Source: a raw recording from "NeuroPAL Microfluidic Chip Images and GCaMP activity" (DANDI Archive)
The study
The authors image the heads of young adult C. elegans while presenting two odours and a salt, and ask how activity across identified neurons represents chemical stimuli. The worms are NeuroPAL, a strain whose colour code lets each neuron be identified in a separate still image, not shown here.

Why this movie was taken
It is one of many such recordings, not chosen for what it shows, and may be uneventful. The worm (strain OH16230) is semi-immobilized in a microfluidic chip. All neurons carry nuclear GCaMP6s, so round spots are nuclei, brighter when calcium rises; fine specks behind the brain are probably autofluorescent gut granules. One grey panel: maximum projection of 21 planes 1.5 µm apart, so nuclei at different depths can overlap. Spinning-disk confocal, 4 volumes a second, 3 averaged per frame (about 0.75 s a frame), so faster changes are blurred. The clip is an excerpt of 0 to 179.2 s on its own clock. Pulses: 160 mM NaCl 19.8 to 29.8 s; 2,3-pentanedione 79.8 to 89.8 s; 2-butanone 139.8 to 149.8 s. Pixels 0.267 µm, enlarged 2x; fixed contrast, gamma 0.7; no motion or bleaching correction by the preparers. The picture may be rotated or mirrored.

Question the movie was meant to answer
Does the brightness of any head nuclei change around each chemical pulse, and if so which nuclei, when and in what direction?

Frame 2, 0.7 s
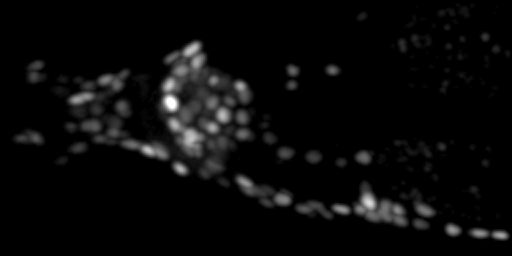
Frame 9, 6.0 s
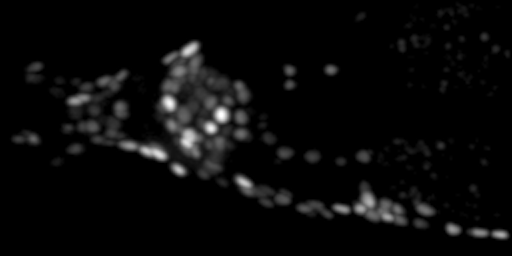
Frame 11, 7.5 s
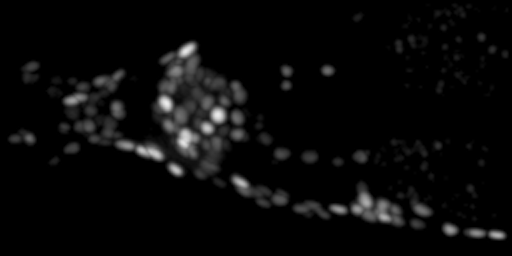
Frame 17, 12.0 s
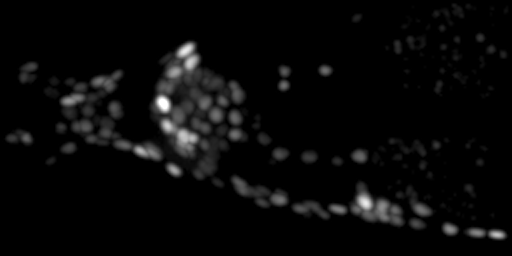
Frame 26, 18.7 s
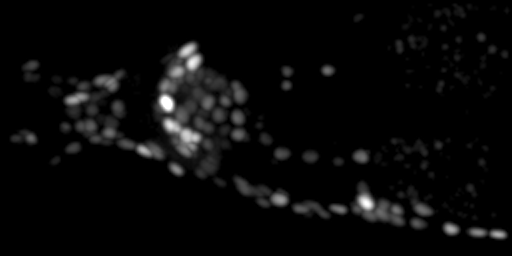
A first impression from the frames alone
Spontaneous bouts are nearly regular, with intervals that lengthen each time. From the times in the notes: half-peak onsets at about 1, 35, 73, 117 and 163 s give intervals of about 34, 38, 44 and 46 s, which grow monotonically and do not follow the 60 s stimulus spacing. Inference: this looks more like a relaxation oscillator or adaptation-and-recovery cycle than random switching. The lengthening could reflect fatigue, light adaptation or a slowly changing arousal state. Four intervals cannot exclude chance.

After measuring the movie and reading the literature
Brain-wide bouts recur, but steady slowing is unproven
In one worm held in a chip, a brain-wide switch in activity came five times in three minutes with gaps between starts growing from 35 to 46 seconds, but in none of 21 cells do the gaps between ends grow steadily, and none of five other worms showed so even a rhythm.

The tests that would decide this, namely full recordings, more cycling worms, neuron identities, a light-dose series and a no-stimulus control, could not be run. The main test that could be run went against the claim: across 26 nuclei that follow the bouts, intervals between bout ends rise at every step in 0 of 21 that could be timed, between peaks in 2 of 25, and between starts in only 8 of 16.

What is seen is clear. In this one movie the brain alternates between two sets of nuclei. One set is high most of the time; five times a second set, led by two cells in the mid-to-rear ganglion, lights for about 5 to 12 s while the first dims. Opposite signs, specks that do not follow and stable cell spacing make motion or focus unlikely, although sideways movement correlates modestly with the bouts (r=0.46). This resembles the forward/reverse command cycle known to persist in immobilised worms; the identity of the cells is inference.

The reader's start times are right: 0.9, 35.8, 73.0, 116.8 and 162.3 s, with intervals of 34.8, 37.3, 43.8 and 45.5 s, not locked to the pulses. The projection, gamma and averaging barely matter to these times: further averaging moves the pair's intervals by at most about 0.2 s. Excerpting does matter. The first start sits on the clip's edge, and only four intervals fit in 179 s.

Four intervals rise by chance one time in 24. The last three do rise by most markers, so slowing is possible, but the nuclei share one set of events and three intervals rise by chance one time in six. Gaps between bouts look like two short and two long, nearer a step than a ramp. The start CV of 0.127 is rare for memoryless switching (P about 0.002 to 0.008), yet unremarkable with a 25 s dead time. Against that remedy, another worm has gaps of 12 and 19.5 s.

Of five other movies, none is as regular. One cycles repeatedly: its starts (26, 45, 51 s) and gaps (12, 19.5, 34.5 s) lengthen, its opposite transitions (37.5, 36, 82.5 s) do not throughout. Two switch mainly near odour pulses and two rarely.

The record says nothing about this and the source papers could not be read. Loss of reorientations with time off food and the dispute over random or predictable switching are already in print. I conclude that the bouts and their start times are real in 1 movie, steady lengthening is not established, and the oscillator, fatigue and light explanations remain untested.

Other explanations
Probabilities, with the best explanation, sum to about 100%.
1. Slow decline in switching rate with time (off-food search decay, light adaptation, fatigue, quiescence) acting on noisy switching: about 22%. For: last three intervals rise by starts, peaks and ends; starts and gaps rise in 1 other cycling worm. Against: ends and peaks drop from first to second interval; 2 short then 2 long gaps cannot separate drift from chance; amplitude fall may be bleaching. Needed tests, not possible here: full recordings, more cycling worms, light-dose control.
2. Slowing relaxation oscillator or adaptation-recovery cycle: about 8%. For: start CV 0.127. Against: 0 of 5 other movies are as regular; gap CV 0.22; the other cycling worm has CV 0.32-0.51. Needed and not run: phase resetting, longer series.
3. One lengthening after bout 3, perhaps set by 2,3-pentanedione, which arrives 1.4 s after the pair's third bout ends: about 7%. For: step fits gaps better. Against: one instance; no control without odour.
4. Bleaching, motion, focus or stimulus entrainment producing the timing: under 3%. Opposite-signed nuclei, specks that do not follow, stable spacing and scattered phases speak against; the r=0.46 with sideways movement is a residual point for motion.

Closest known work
Nearest: PMC7014571 (opened, passages): nervous-system-wide forward/reverse cycle, about 0.05 Hz, persisting in immobilised worms. Same: spontaneous antiphase brain-wide cycle without movement. Differs: here about 0.025 Hz. Left as new: only the ordering of start intervals in one worm, which is not robust.
PMC12310198 (opened, passages): off food, reorientation rate decays while events stay Poisson. Same: intervals lengthen on average. Differs: freely moving, 45 min.
PMC6624016 (opened, passages): in whole-brain recordings, phase along a loop predicts the next command switch up to 30 s ahead better than a dwell-time null. Same: argues against purely random switching. No lengthening seen in passages read.
PMC12768384 (opened, passages): limit cycles called too simplistic because transitions are irregular; mean dwell 0.2-0.33 min. A model.
PMC4798983 (opened, passages): exponential dwell times from stochastic command neurons; freely moving.
PMC6834590 (opened, passages): spontaneous quiescence in microfluidic chips, with whole-brain imaging; no command-interval trend in passages read.
PMC13661047 (opened, passages): head-neuron activity in restrained worms under stimuli; no interval statistics in passages read.
PMC8560089 (not opened, abstract): relaxation oscillator for undulation, a different rhythm.

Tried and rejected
Steady lengthening across nuclei and phase markers: fails for ends (0 of 21) and peaks (2 of 25). Stimulus entrainment: no fixed phase. Motion, granules, saturation: do not explain opposite-signed changes. Effect of display gamma and of 2- or 4-frame extra averaging on the pair's intervals: at most about 0.2 s. Memoryless switching without dead time: disfavoured. A shared dead time of 20 s or more: contradicted by gaps of 12 and 19.5 s in rec_16006552, if the same state. My first draft's 'recovery time of at least about 20 s' is withdrawn. The event detector gives ragged results in rec_16006547 and rec_16006544, so these were judged with the traces. Could not be run: full recordings (about 40 s before and 20 s after the clip), neuron identity, light dose, no-stimulus control.

